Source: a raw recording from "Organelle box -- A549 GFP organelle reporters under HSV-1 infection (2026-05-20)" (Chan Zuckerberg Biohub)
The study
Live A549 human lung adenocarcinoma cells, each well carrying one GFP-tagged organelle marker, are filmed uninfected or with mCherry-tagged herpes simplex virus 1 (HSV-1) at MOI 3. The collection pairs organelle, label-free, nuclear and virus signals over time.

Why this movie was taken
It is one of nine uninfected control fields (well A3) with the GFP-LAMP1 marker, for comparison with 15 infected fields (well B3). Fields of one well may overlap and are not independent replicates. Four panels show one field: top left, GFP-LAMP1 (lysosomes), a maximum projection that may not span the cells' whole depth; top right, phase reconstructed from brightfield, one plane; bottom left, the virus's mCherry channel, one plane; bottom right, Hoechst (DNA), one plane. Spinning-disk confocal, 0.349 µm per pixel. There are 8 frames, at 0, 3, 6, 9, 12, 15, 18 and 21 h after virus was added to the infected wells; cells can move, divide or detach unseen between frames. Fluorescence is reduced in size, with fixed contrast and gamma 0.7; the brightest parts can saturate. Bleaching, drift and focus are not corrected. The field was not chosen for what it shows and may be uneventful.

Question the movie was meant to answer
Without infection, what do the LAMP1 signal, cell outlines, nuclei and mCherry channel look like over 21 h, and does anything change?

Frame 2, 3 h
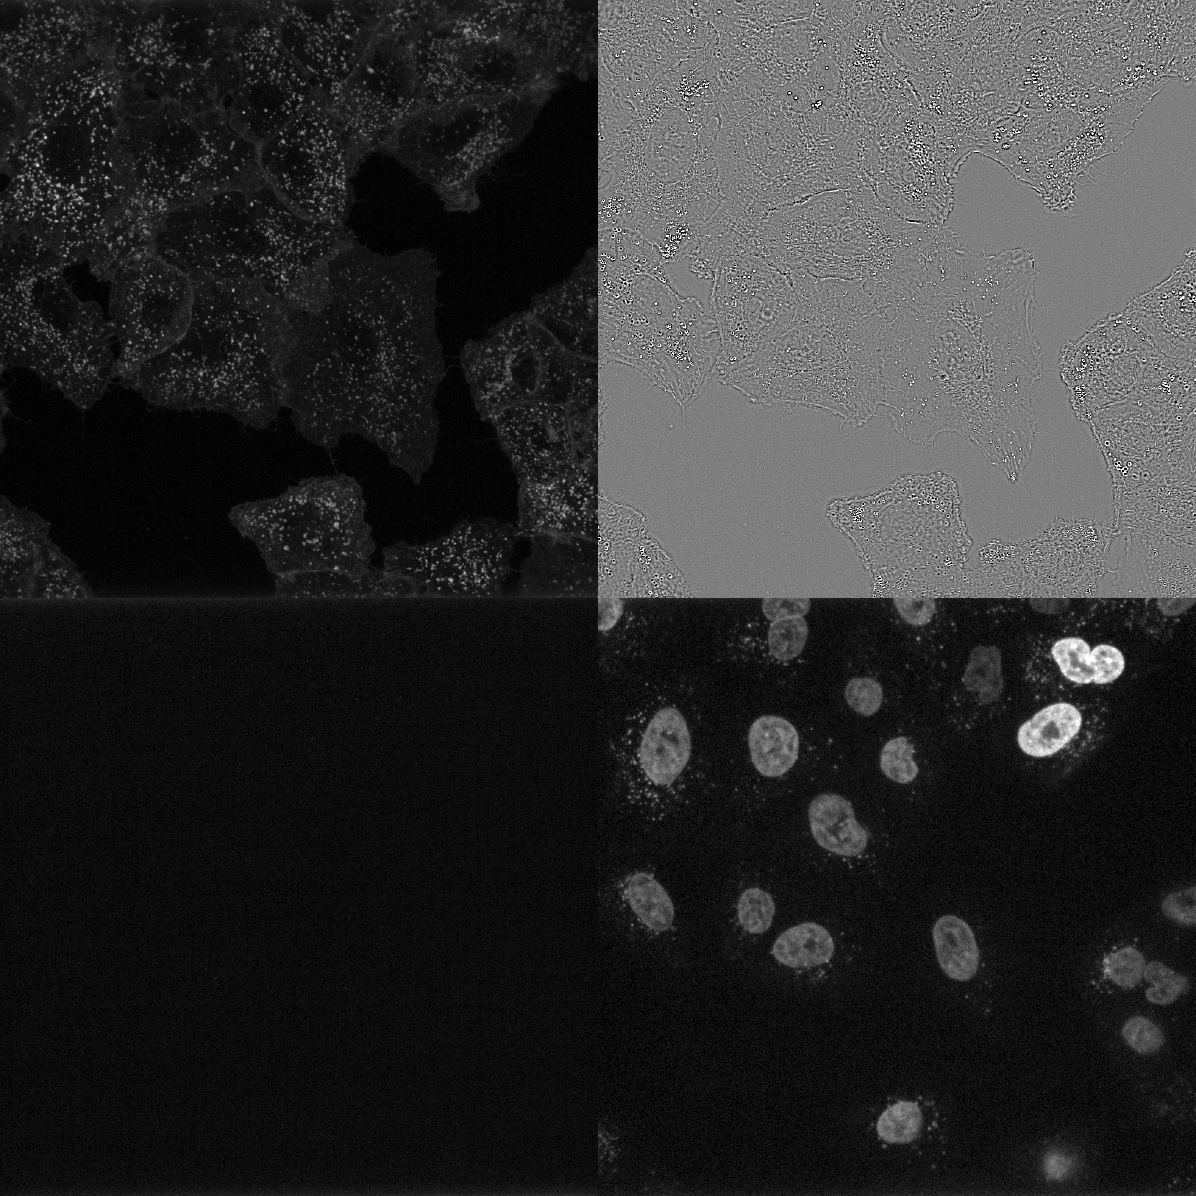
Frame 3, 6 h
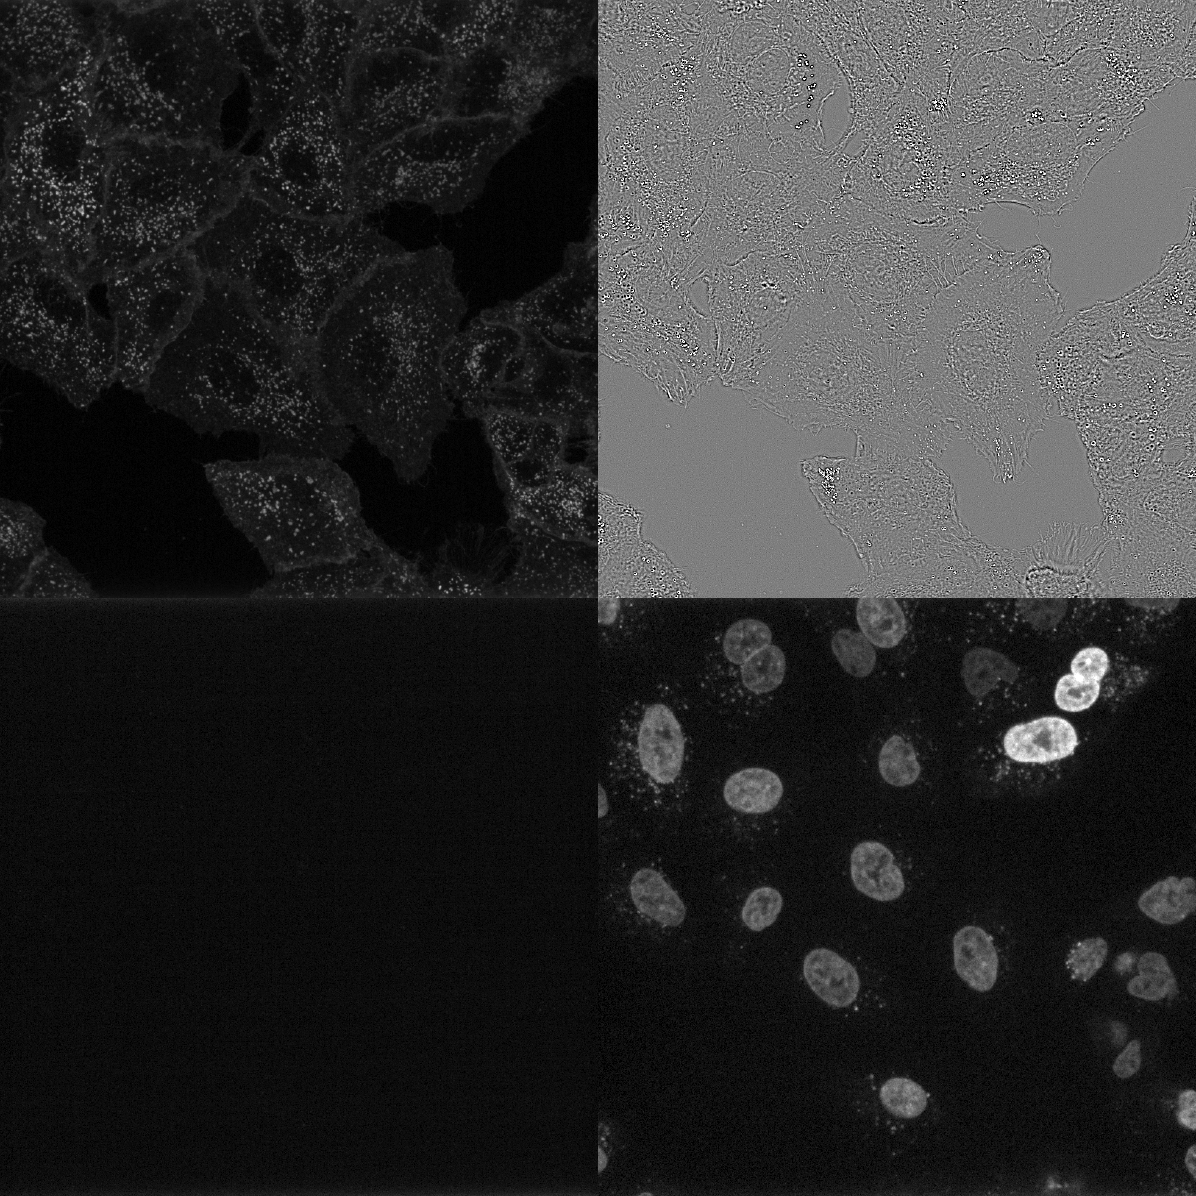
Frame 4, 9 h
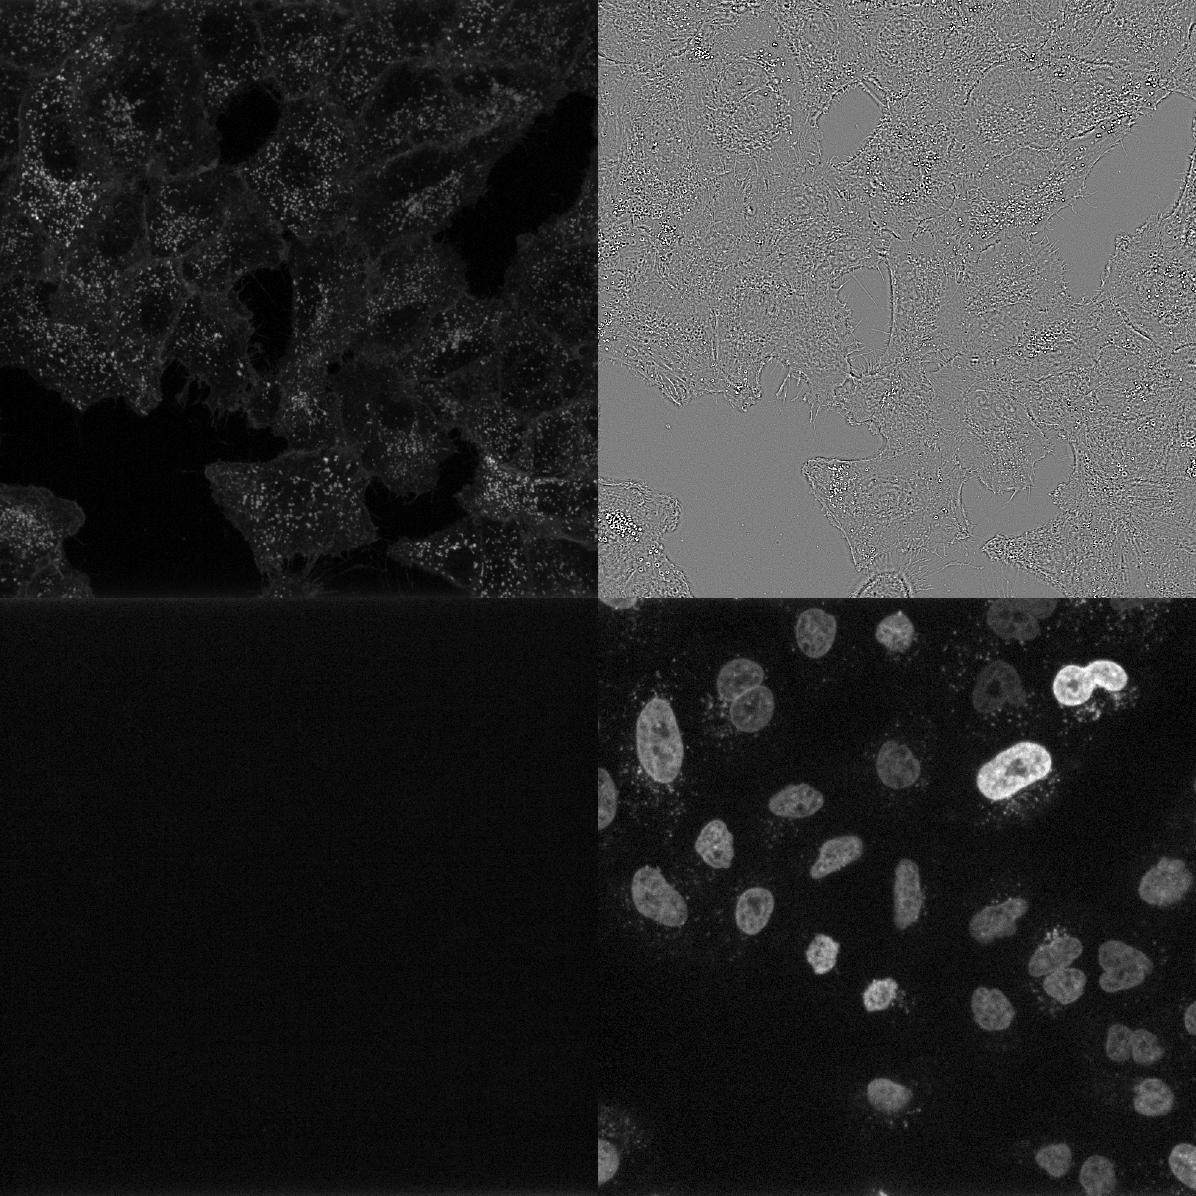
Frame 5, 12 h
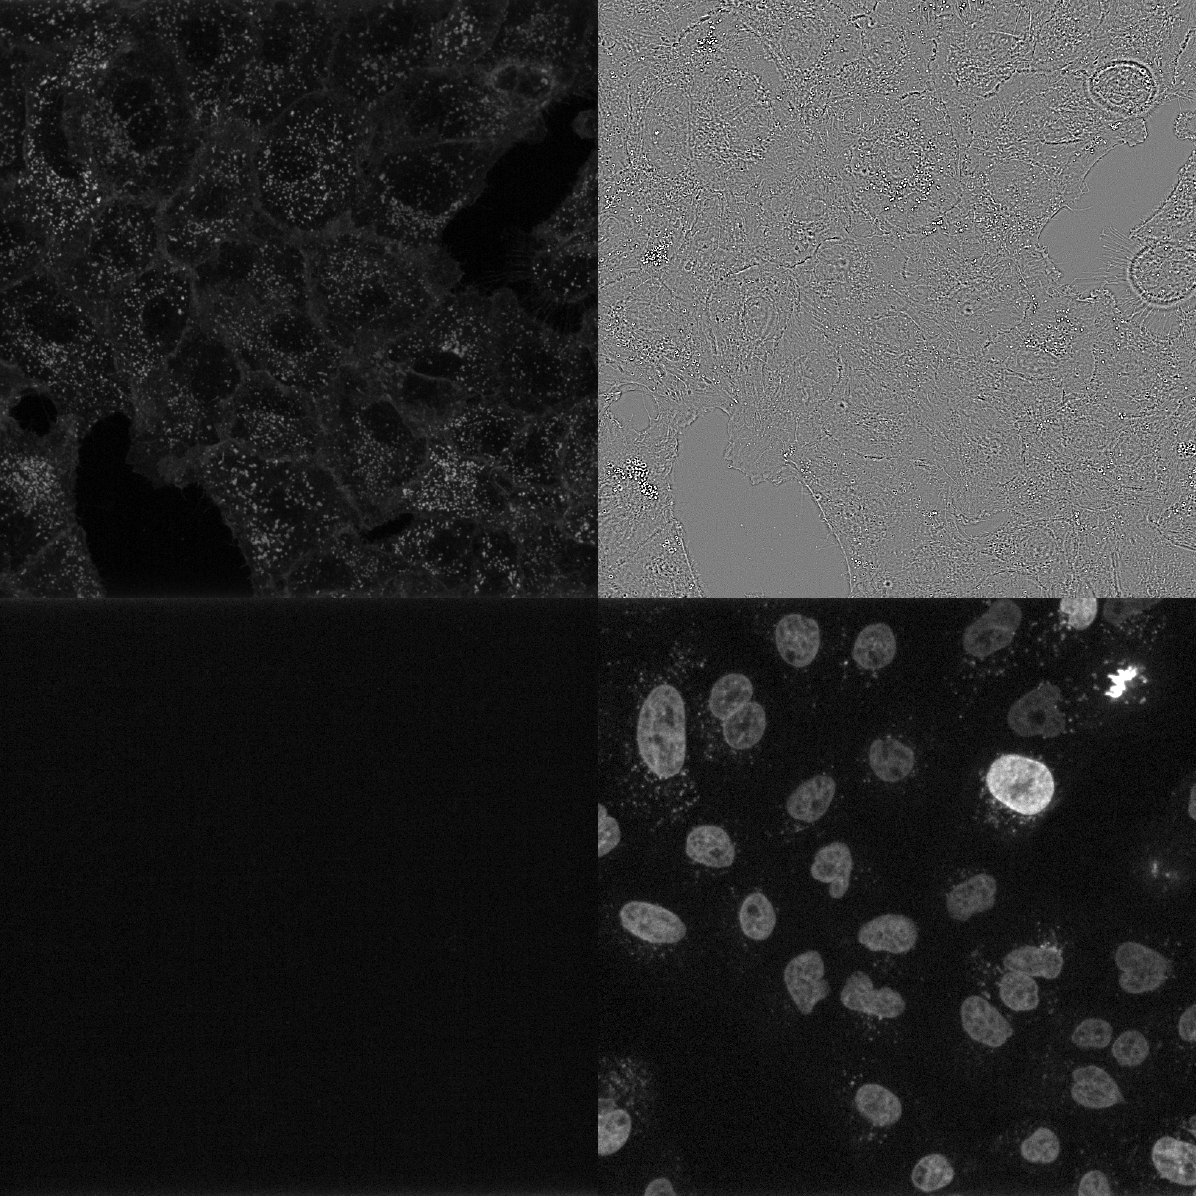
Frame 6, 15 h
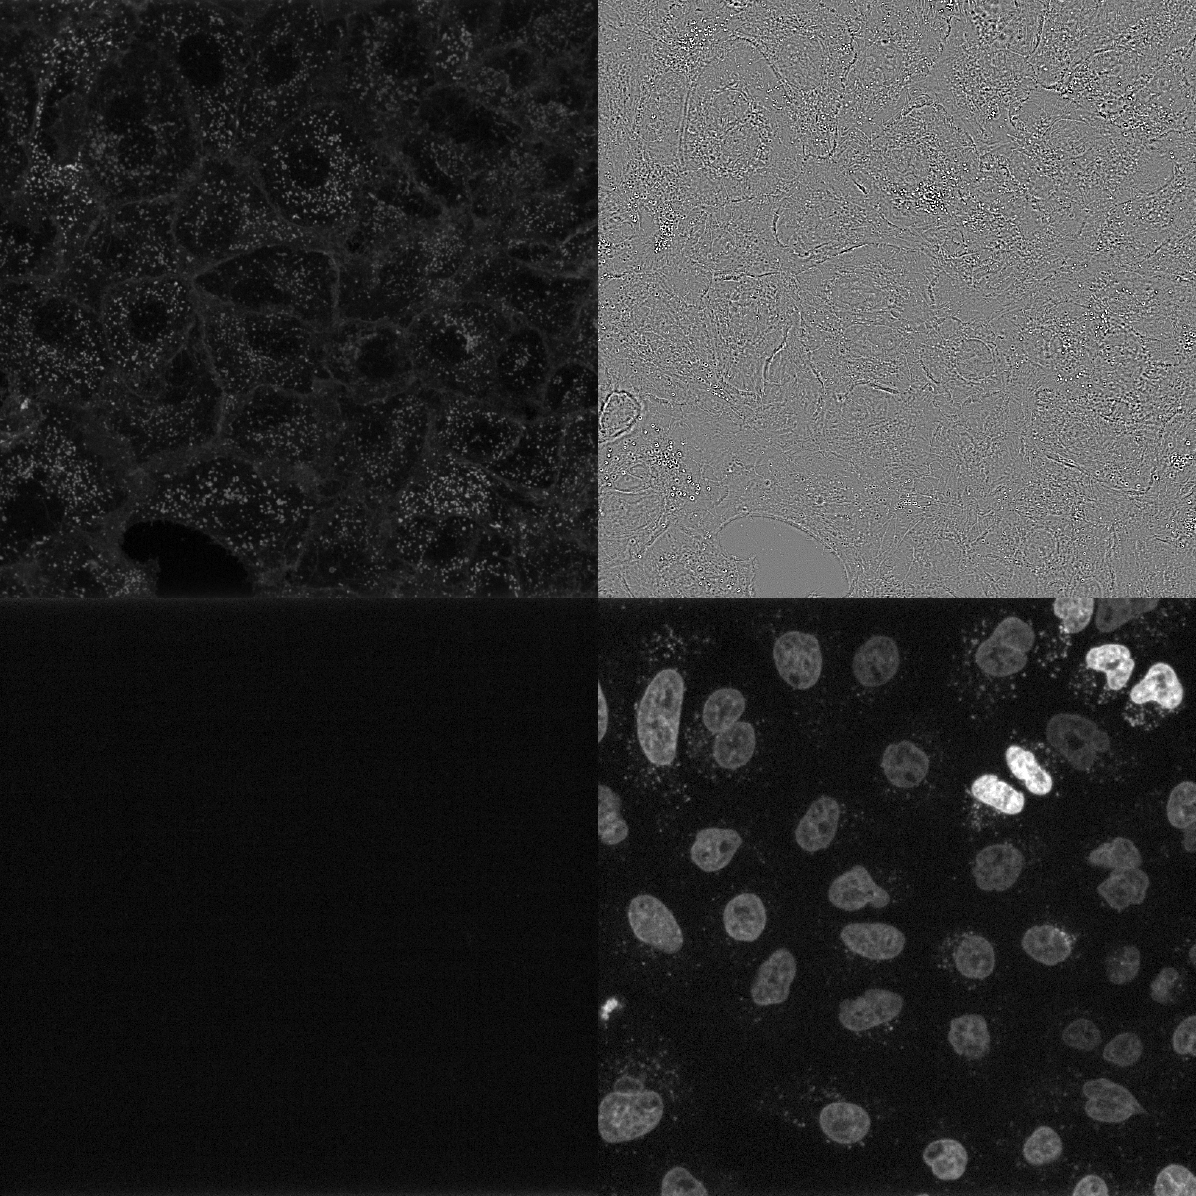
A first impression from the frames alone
A nuclear pair stays in contact for about 18 h without dividing: candidate binucleate cell. From 3 to 21 h what appears to be the same pair of similar nuclei can be followed along a smooth path. The nuclei touch or overlap at every frame and change their mutual angle, but neither separates nor divides. Other presumed daughters move apart within 3–9 h, and visible nuclei in the field more than double over the movie. At 0 h the likely precursor position holds what looks like a single nucleus, so the pair could come from a division before 3 h whose cytokinesis failed. Two nuclei lying over one another at 0 h would look the same. Known biology allows tetraploid binucleate cells to arrest or delay their cycle; that this pair does so is a guess. The notes did not follow it.

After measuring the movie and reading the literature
A lung cancer cell keeps two nuclei
In an uninfected lung cancer culture, one cell very probably holds two touching nuclei for at least 18 hours without dividing, but three of nine single-nucleus neighbours also did not divide in that time and a second field has a similar cell.

What cannot be tested comes first: there is no membrane marker, z-stack, ploidy measure or cell-cycle marker, so arrest and the origin of the two nuclei are untested.

The observation holds for one pair. It is in contact in 7 of 7 frames from 3 to 21 h, while drifting down the left of the field; centres stay 11.8-13.5 µm apart in the 6 frames where both are fully visible. No division or separation appears, at 3 h sampling.

Is it one cell? The LAMP1 channel shows cell edges as pale bands. By eye, one band surrounds both nuclei and one lysosome cluster lies beside their cleft. My first measure of the cleft used a window that grew with nuclear spacing and so favoured this answer. With a fixed window the pair scores 14-28, and 25 of 26 automatically found near pairs score higher in the same frames; one bright touching pair ties it. Against this, the margin shrinks to 5-7 units at 15-21 h, a faint punctate line is visible from 12 h, and 17 of 170 near pairs over four control movies score 28 or less. The case rests on all frames together and on the picture, and binucleate is about 90% likely.

Could processing create it? Two overlapping cells could look alike in a LAMP1 projection of limited depth combined with a single DNA plane, and this is the main remaining rival. Fading lowers the signal but cannot make two nuclei. Edge cropping probably did create the "single precursor" at 0 h: that nucleus touches the top edge, and its 180 µm2 matches one of the later pair (182) rather than the 308-338 of four nuclei about to divide. The missing nucleus was not seen.

Not dividing is unremarkable. Of 9 mononucleate neighbours followed from 3 h by eye, 6 divided and 3 did not. Flat single-plane Hoechst is not evidence of arrest.

A second binucleate cell is followed in field A_3_8 for 8 of 8 frames: 1 of 3 other control movies, same well. The infected field was not scored.

The record does not mention this, and no paper was found. The nearest paper opened, PMC13147676, reports spontaneous binucleation in mouse fibroblasts, mostly by failed cytokinesis, with some cells staying binucleate. PMC554097 covers poor cycle progress of drug-made binucleates and disputes a tetraploidy checkpoint; PMC6199859 covers drug-induced multinucleate A549. What remains is one more ordinary example.

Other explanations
1. Two cells with apposed or overlapping nuclei, about 7%. For: faint cleft line from 12 h; narrow late margin; projection depth. Against: cleft LAMP1 14-19 at 3-9 h, shared outline and lysosome cluster, constant contact while drifting.
2. One deeply lobed nucleus bridged out of plane, about 3%. For: single DNA plane. Against: two smooth complete envelopes and a changing angle.
3. Origin by division at 0-3 h with failed cytokinesis (first reader), about 10%. For: one nucleus seen at 0 h. Against: it touches the field edge; its visible 180 µm2 matches the lower nucleus at 3 h (182), while four nuclei seen to divide next measured 308-338 at 6 h; the pair at 3 h is not small and condensed like fresh daughters (146-148 at 9 h). The off-screen second nucleus itself was not seen.
4. Cell fusion as origin: cannot be tested.
5. Tetraploid arrest: untested. Two of 2 binucleate cells undivided against 3 of 9 mononucleate is compatible with chance (exact probability about 0.18, worked from the counts, and across two fields).

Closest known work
PMC13147676 (opened), nearest: untreated mouse embryonic fibroblasts become binucleate in culture, over 80% of genome-doubling events by cytokinesis failure; roughly 30% of binucleate cells divide, and during reprogramming some stay binucleate. Same: spontaneous, live imaging, persistence. Differs: mouse primary cells, many cells, origin filmed.
PMC554097 (opened): binucleate human fibroblasts after cytochalasin, 11% in S phase at 24 h, yet the authors argue against a tetraploidy checkpoint. Differs: drug-induced.
PMC6199859 (opened): staurosporine makes A549 polyploid and multinucleate; a significant polynucleate giant-cell fraction in treated but not untreated cultures. Same line; drug and giant cells differ.
PMC4910772, PMC5355243, PMC5287111, PMC4224386: seen in searches, not opened.
What is left as new: only this instance, in untreated A549 with LAMP1; no new principle.

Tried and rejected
Edge matching to find the pair at 0 h in an adjacent field: no consistent match. Integrated Hoechst as ploidy: single plane and fading. Automatic segmentation: merged or unevenly split the pair, so hand seeds were used. Phase: no decisive border. Unfiltered cleft LAMP1 maximum: set by single lysosomes (60.7 at 12 h). The outer-outline values 45-63 from a check are dropped as a comparison, because they take a maximum over a long radius that includes lysosomes. The spacing-dependent seam window was replaced by a fixed one. The touching pair scored at 39 and 47 was not rigorously followed to separation.

